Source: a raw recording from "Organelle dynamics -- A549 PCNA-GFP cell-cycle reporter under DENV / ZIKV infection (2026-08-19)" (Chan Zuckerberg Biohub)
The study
Live A549 human lung adenocarcinoma cells, endogenously tagged with PCNA-GFP (a cell-cycle reporter that marks S-phase replication foci), are filmed uninfected (well B2), with Dengue virus (B3) or with Zika virus (B4), both viruses at MOI 5. 70,000 cells were seeded per well. Imaging is in 3D on the mantis label-free and light-sheet microscope.

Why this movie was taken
It is one of 25 Zika fields in well B4, part of a systematic collection comparing organelle and cell-cycle dynamics across conditions; it was not chosen for what it shows. Left: PCNA-GFP fluorescence (white), a projection that may not span the full cell depth, reduced in size, gamma 0.55, fixed contrast; the brightest parts can saturate. Right: label-free phase of the same field, one plane. 67 frames, 30 min apart, from 5 h to 38 h after infection; 0.227 µm per pixel. The virus was added before filming. No channel reports which cells are infected. Bleaching, drift and focus are uncorrected. Fields of one well can overlap, so they are not independent replicates.

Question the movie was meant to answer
How do the PCNA signal, cell cycle and cell appearance behave over time in a Zika-exposed culture, and do they differ from uninfected or Dengue-exposed cells?

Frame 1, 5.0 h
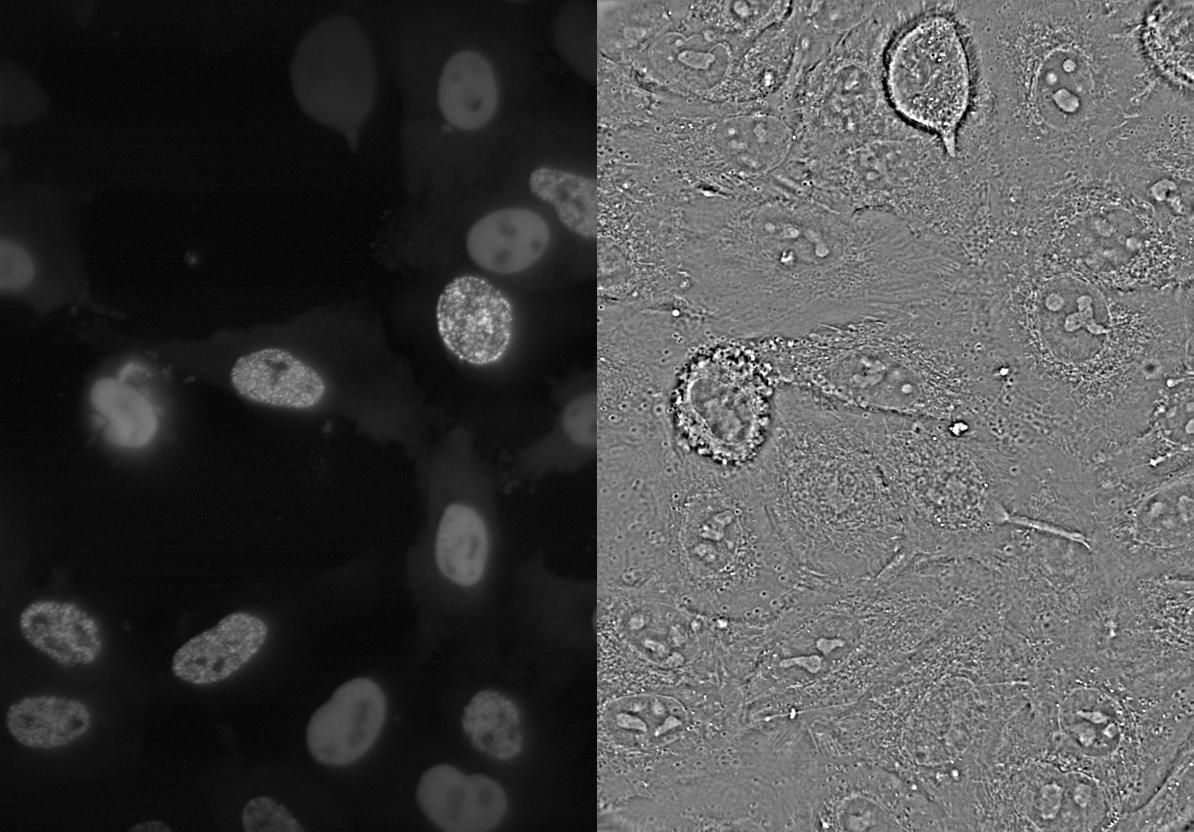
These are A549 lung carcinoma cells in an adherent layer. PCNA, the sliding clamp that tethers DNA polymerase to its template, is spread through the nucleoplasm in G1 and G2, gathers at replication sites in S phase, and disperses through the cell when the nuclear envelope breaks down at mitosis. Zika virus replicates on remodelled ER membranes in the cytoplasm, so the test is whether infection alters host cycling, nuclear organisation or survival. At 5 h, entry and early translation are probably under way in infected cells, but nothing here identifies those cells.

The culture is asynchronous and actively replicating its DNA. About half of the labelled nuclei carry many fine PCNA foci, a pattern typical of early to mid S phase, while others are smooth and so in G1 or G2, which one frame cannot separate. Dark gaps in the PCNA match nucleoli seen in phase. Near the top, a rounded cell with dim PCNA throughout is probably mitotic. Another rounded cell, left of centre, has a blebbed margin and a lobed, bright nucleus; it may be dying or poorly attached, and this early Zika need not be the cause. Several flat cells have clear nuclei in phase but almost no PCNA-GFP, so the reporter misses part of the population.

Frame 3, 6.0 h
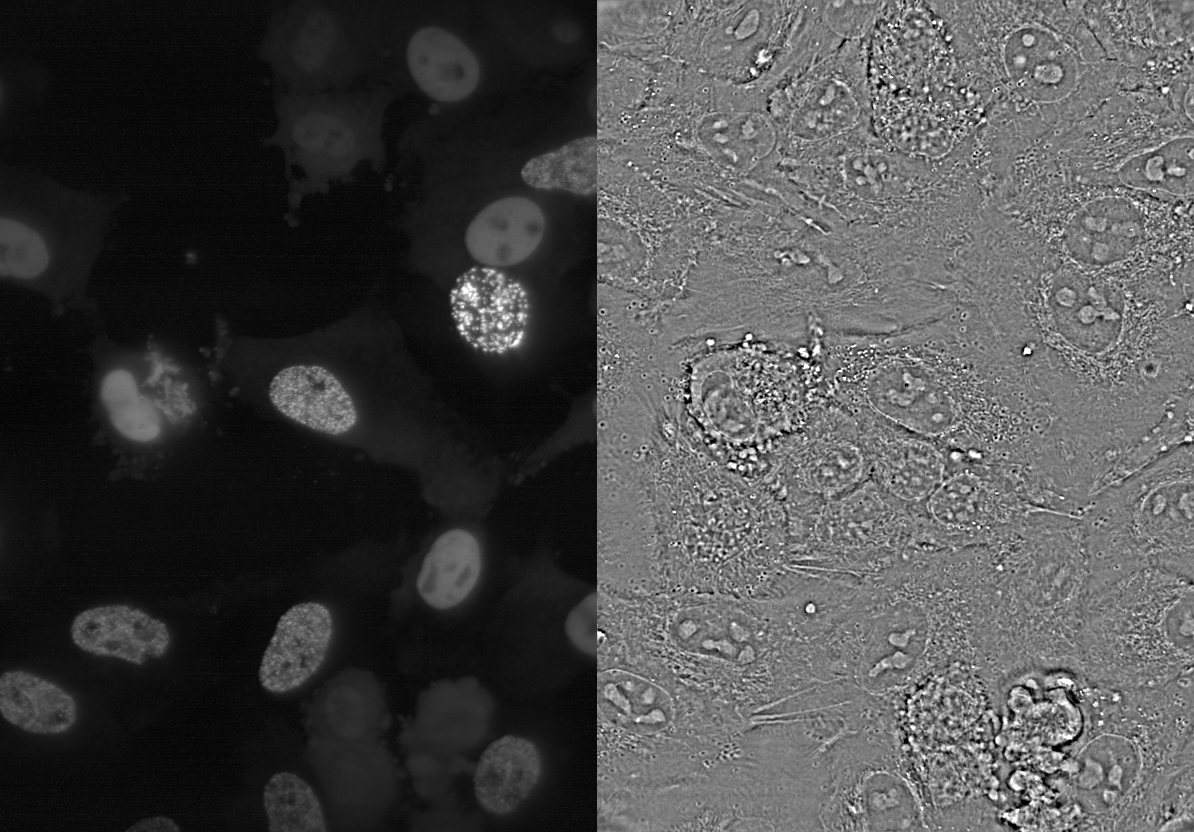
Cells in this Zika-exposed culture are completing mitosis without an obvious block. The rounded cell noted near the top has split into two spreading daughters, confirming it was mitotic, and their re-forming nuclei are only beginning to regain PCNA. Near the bottom, two smooth nuclei dispersed their PCNA through rounded cells by 5.5 h as their envelopes broke down, so these were late G2 cells. One now has paired daughters; its neighbour is blebbing heavily, probably during cytokinesis, though death is not excluded. In phase, two reporter-poor cells below the blebbed cell also appear to have divided: two rounded pairs at 5.5 h gave four flat cells with small nuclei.

The brightest S-phase nucleus has swapped fine foci for fewer, larger, brighter ones, as expected when replication moves into later-replicating heterochromatin. Other replicating nuclei keep fine foci. The blebbed, lobed cell persists, weakening the case for imminent death. Whether any of these cells are infected remains unknown.

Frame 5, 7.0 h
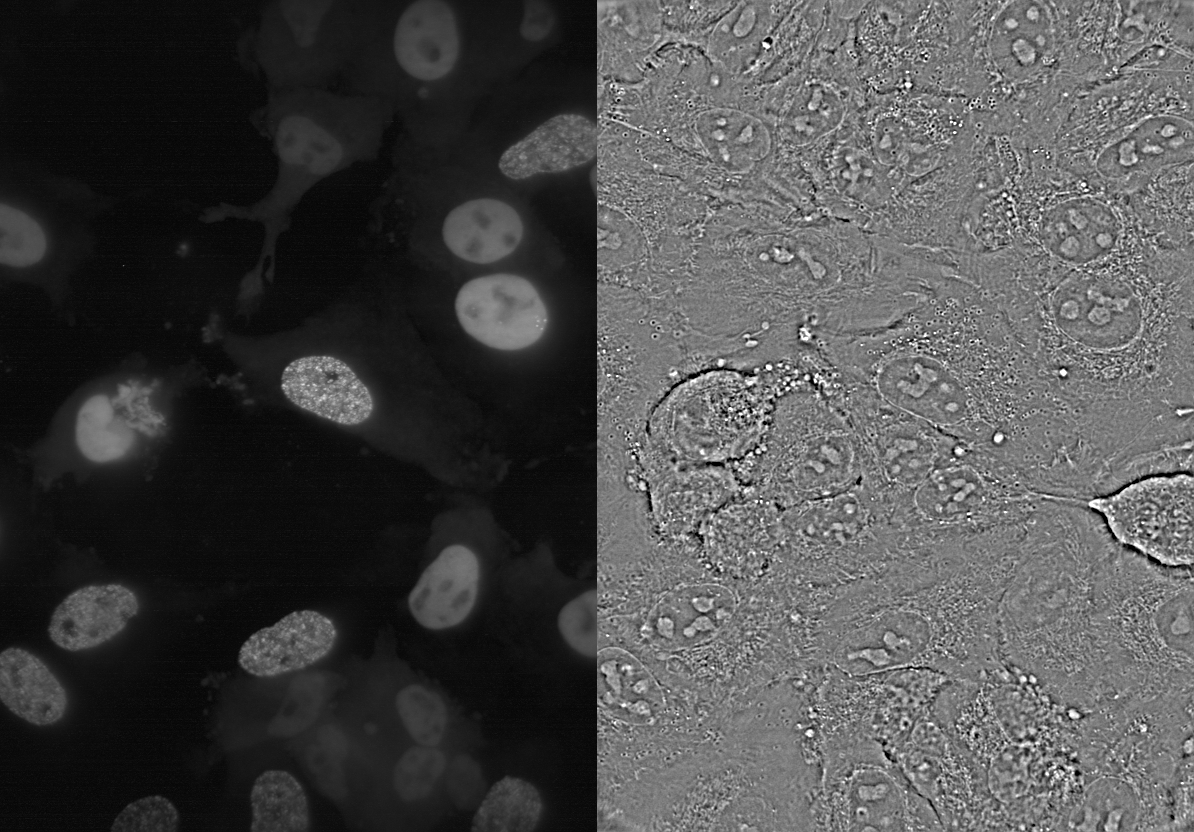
Cells in this Zika-exposed culture are still completing both S phase and mitosis. The late-replicating nucleus condensed its PCNA into fewer, larger foci at 6.5 h. By 7 h it is almost smooth, with a few spots left at one edge, so PCNA is unloading as the last heterochromatin finishes replicating. That places this cell at the S/G2 boundary, a call its smooth appearance alone could not support. The other replicating nuclei remain finely focal.

The heavily blebbing cell near the bottom was dividing, not dying: its blebs resolved, and four dim nuclei from the two mitoses there are regaining PCNA as their envelopes re-form. Beside its two close-set nuclei lies a smaller PCNA-positive body with no nucleus, so that violent cytokinesis probably pinched off a piece of cytoplasm. Below the persistent lobed cell, a reporter-poor cell rounded up, showed a metaphase plate in phase at 6.5 h and has two daughters by 7 h, an apparently normal pace. The lobed cell has a smoother margin, further weakening the case for death. A reporter-poor cell newly rounded at the right edge may be entering mitosis. No Zika-specific effect is evident.

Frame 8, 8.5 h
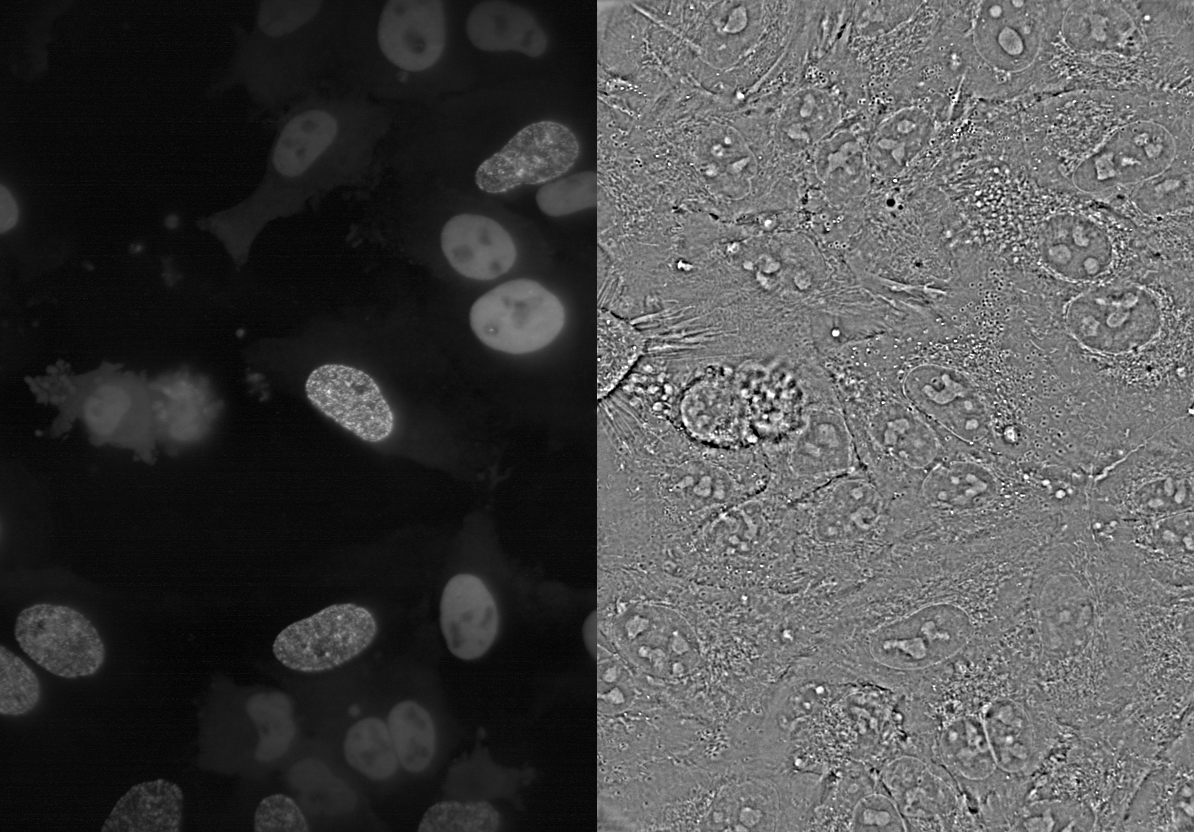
The persistently lobed cell was not dying: it has gone through mitosis, so the death reading from 5 h was wrong. By 7.5 h its nuclear envelope had broken down, releasing PCNA evenly through a rounded cell. By 8 h it had pinched into two, and at 8.5 h both halves are blebbing, with PCNA starting to re-concentrate in at least one new nucleus. Blebbing at this stage probably reflects cortical contractility during cytokinesis. The reporter-poor cell at the right edge also divided, giving rounded daughters at 7.5 h that had flattened by 8 h.

The late-replicating nucleus has lost nearly all its remaining foci and is now probably in G2. The central replicating nucleus stays densely focal, with foci more prominent along its rim, perhaps marking a move toward mid S phase. Earlier daughters have smooth, PCNA-refilled nuclei with clear nucleoli, consistent with early G1. Mitosis still finishes promptly in these cells, whose infection status is unknown.

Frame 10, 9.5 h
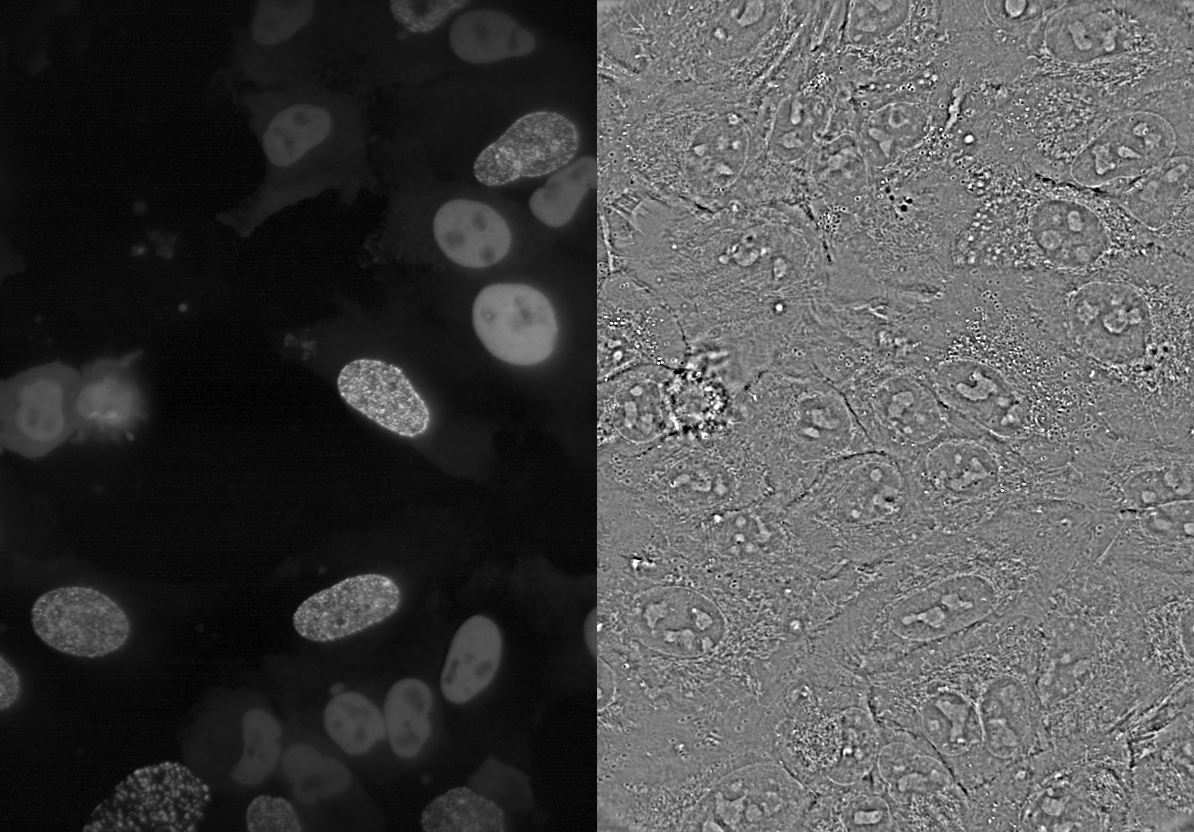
One cell has apparently entered S phase, and another is moving into late replication, so DNA synthesis is still both starting and progressing in this Zika-exposed culture. The cell at the top edge had a smooth nucleus at 8.5 h. By 9 h it carried PCNA foci, and phase shows the same large oval nucleolus, so it was probably in G1 and has now loaded clamps at origins. It is partly leaving the field, which limits the call. The nucleus at the bottom edge changes from fine to coarse, well-separated foci, as the earlier cell did when replication reached heterochromatin. The central and lower-middle nuclei show a clearer rim of foci, supporting a move into mid S.

The daughters of the lobed cell are recovering unevenly: one has flattened around a defined, PCNA-filled nucleus, while its sister stays rounded and ruffled. Delayed spreading is likelier than death so far. The late-replicating cell remains smooth, consistent with G2, and has not entered mitosis.

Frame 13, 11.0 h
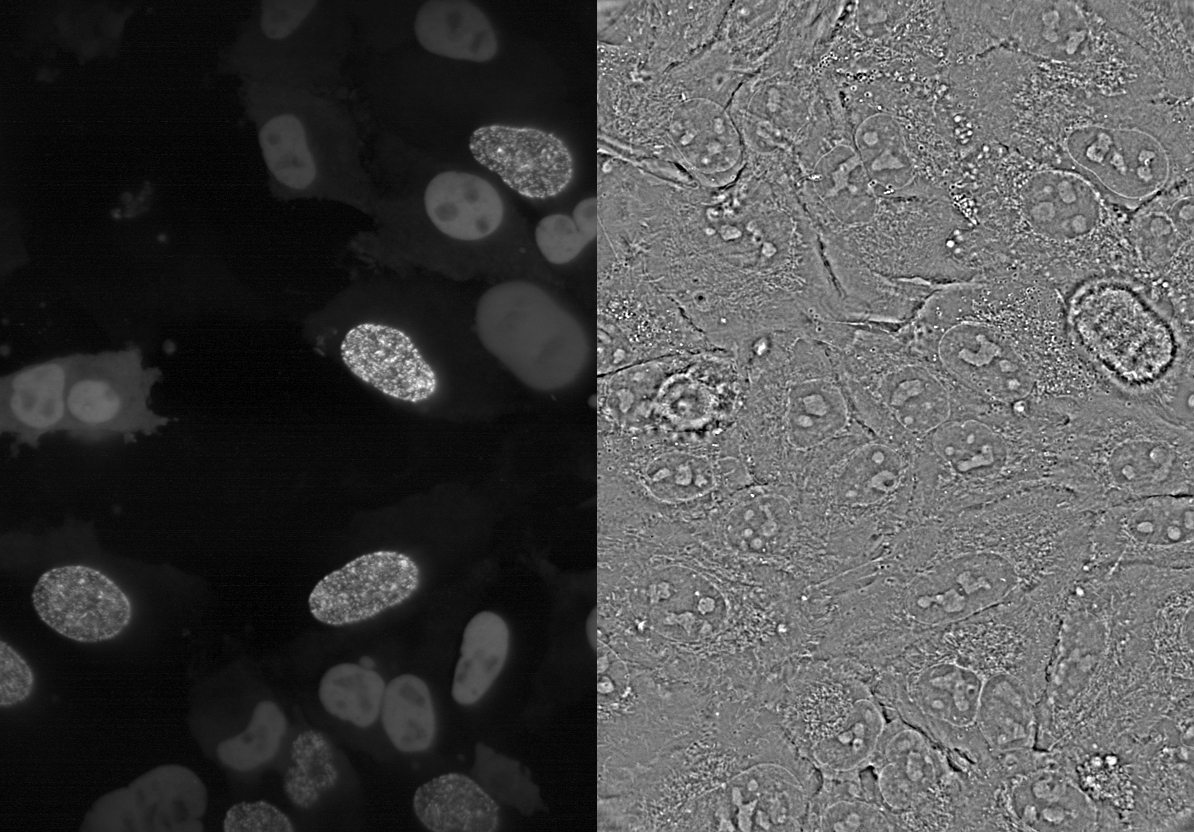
The culture is still moving through all three cell-cycle transitions: S-phase entry, S-phase exit and mitosis. The bright, smooth nucleus to the right of the central replicating one, apparently the late-replicating cell followed since 6 h, lost its sharp nucleolar gaps by 10.5 h, as in prophase. By 11 h its envelope had broken down: PCNA is diluted through a rounded cell, with a faint darker band where condensed chromosomes probably exclude it. If the tracking is right, G2 took about 3 h and supports the earlier G2 call.

At the bottom edge, the coarse-foci nucleus dimmed by 10 h and was smooth by 10.5 h, so its last heterochromatin clamps unloaded quickly. Just above it, one of the dim daughters born near 6 h developed foci from about 10 h, suggesting S entry after a short G1, though PCNA also gathers at repair sites. The other three remain smooth.

The lobed cell's slow daughter now has a defined nucleus and is spreading, supporting delayed recovery. The central nucleus remains in S phase. No Zika-specific block is evident.

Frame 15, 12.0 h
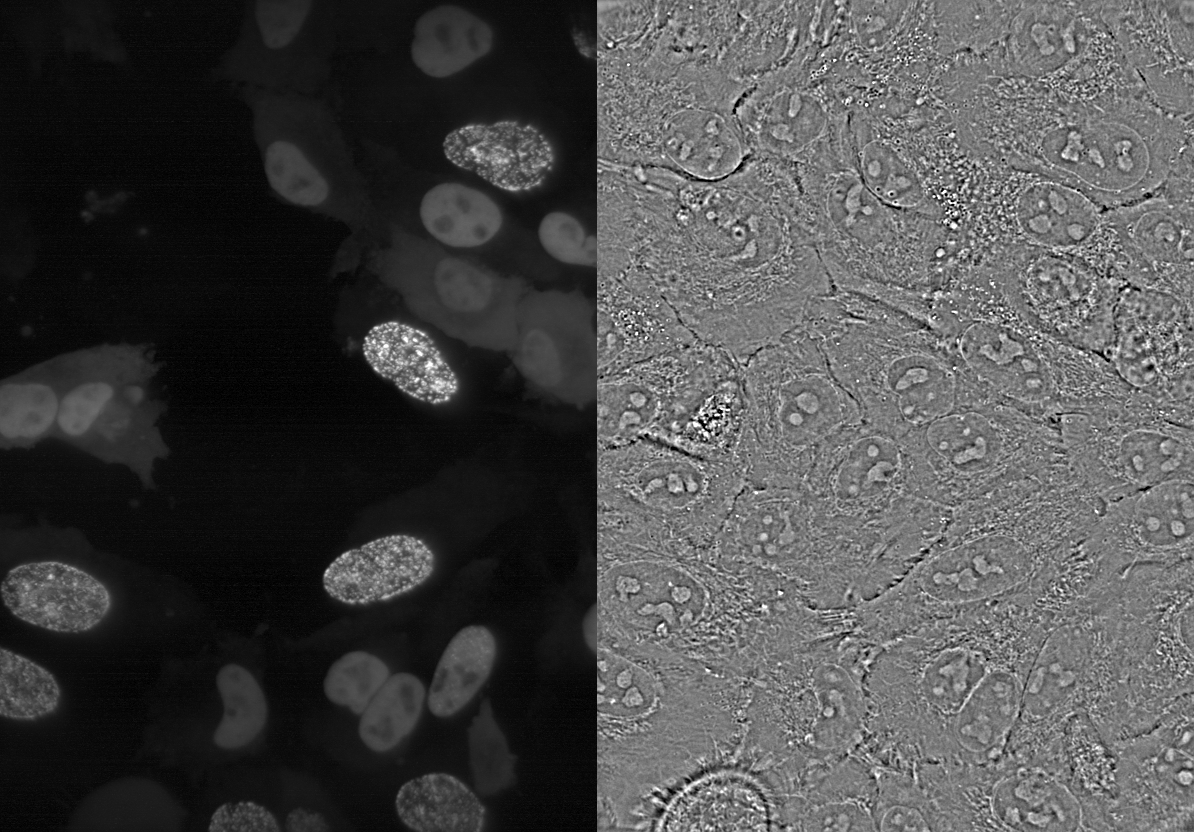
The cell seen in mitosis at 11 h has divided normally, and another has entered mitosis. The first had split into two blebby daughters by 11.5 h, and by 12 h both have flattened while PCNA re-enters their defined nuclei. At the bottom edge, a smooth nucleus was still intact at 11.5 h. By 12 h its PCNA is diluted through a rounded cell, so its envelope has broken down. If this is the coarse-foci nucleus that became smooth by 10.5 h, its G2 lasted only about 1.5 h.

The upper-right replicating nucleus now concentrates PCNA along its rim and around its nucleoli, as expected in mid S when replication reaches peripheral and perinucleolar chromatin. The central nucleus has larger, more separated foci, so it is progressing rather than stalled. An elongated smooth nucleus to the lower right is becoming finely granular, possibly early S entry.

The lobed cell's slow daughter has now flattened, confirming recovery. A small PCNA-positive body beside its nucleus could be a micronucleus or a cytoplasmic bleb.

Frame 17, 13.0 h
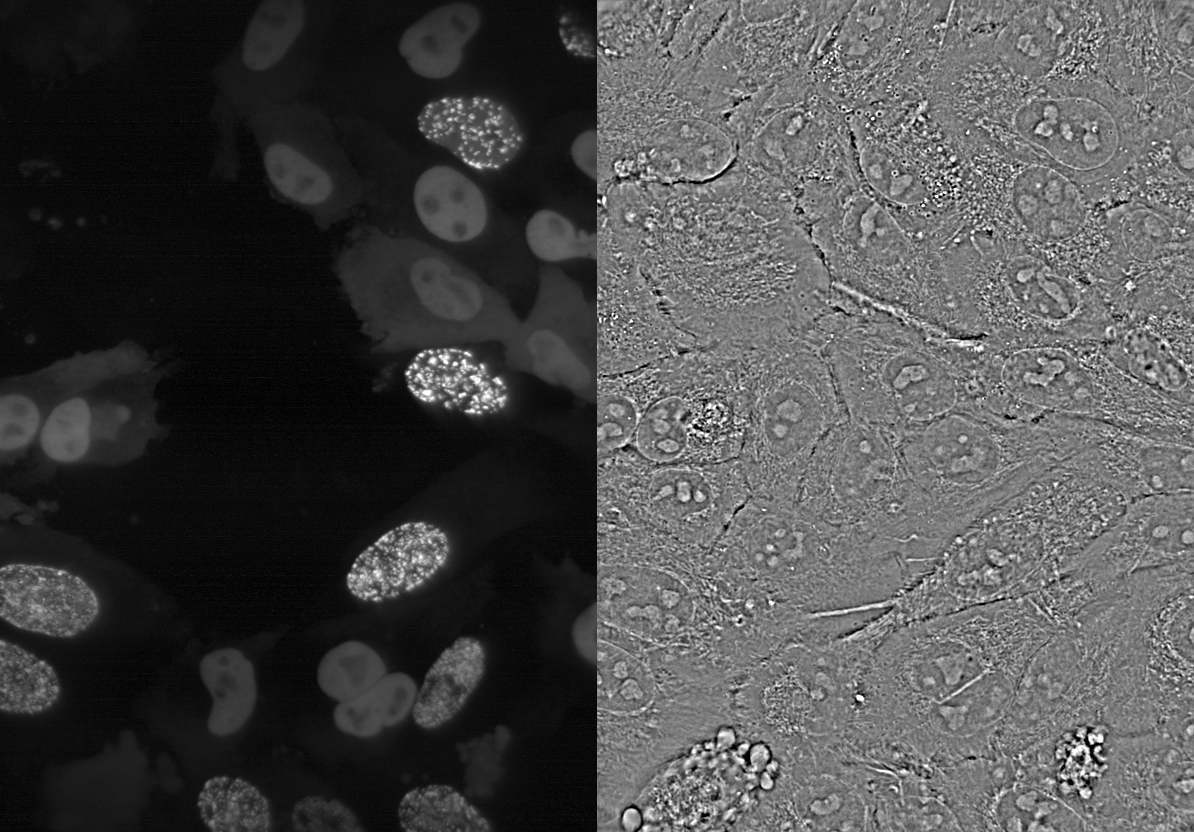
S phase is advancing in several cells at once in this Zika-exposed culture. The upper-right nucleus has exchanged its rim and perinucleolar pattern for discrete, well-separated foci over a darker nucleoplasm, so it has moved from mid to late S within about an hour. The central nucleus's clamps are gathered into fewer, coarser, very bright foci, as expected once replication reaches heterochromatin. The elongated lower-right nucleus, finely granular at 12 h, is now clearly focal, supporting its entry into S.

The mitotic cell at the bottom edge began blebbing by 12.5 h and remains raised and heavily blebbed, with dim, irregular PCNA. Earlier cells blebbed during cytokinesis and recovered, but no paired daughters are resolved here yet, so failed division or death remains possible. To its right, a dim PCNA-positive body has contracted into a compact, vesicle-filled mass. It traces back to the piece without a nucleus beside the 6 h division, so it is probably a dying cell fragment left by that cytokinesis, with no need to invoke Zika.

The lobed cell's daughters keep intact, smooth nuclei; the small PCNA patch beside one now looks diffuse and overlaps granular cytoplasm, weakening the micronucleus reading.

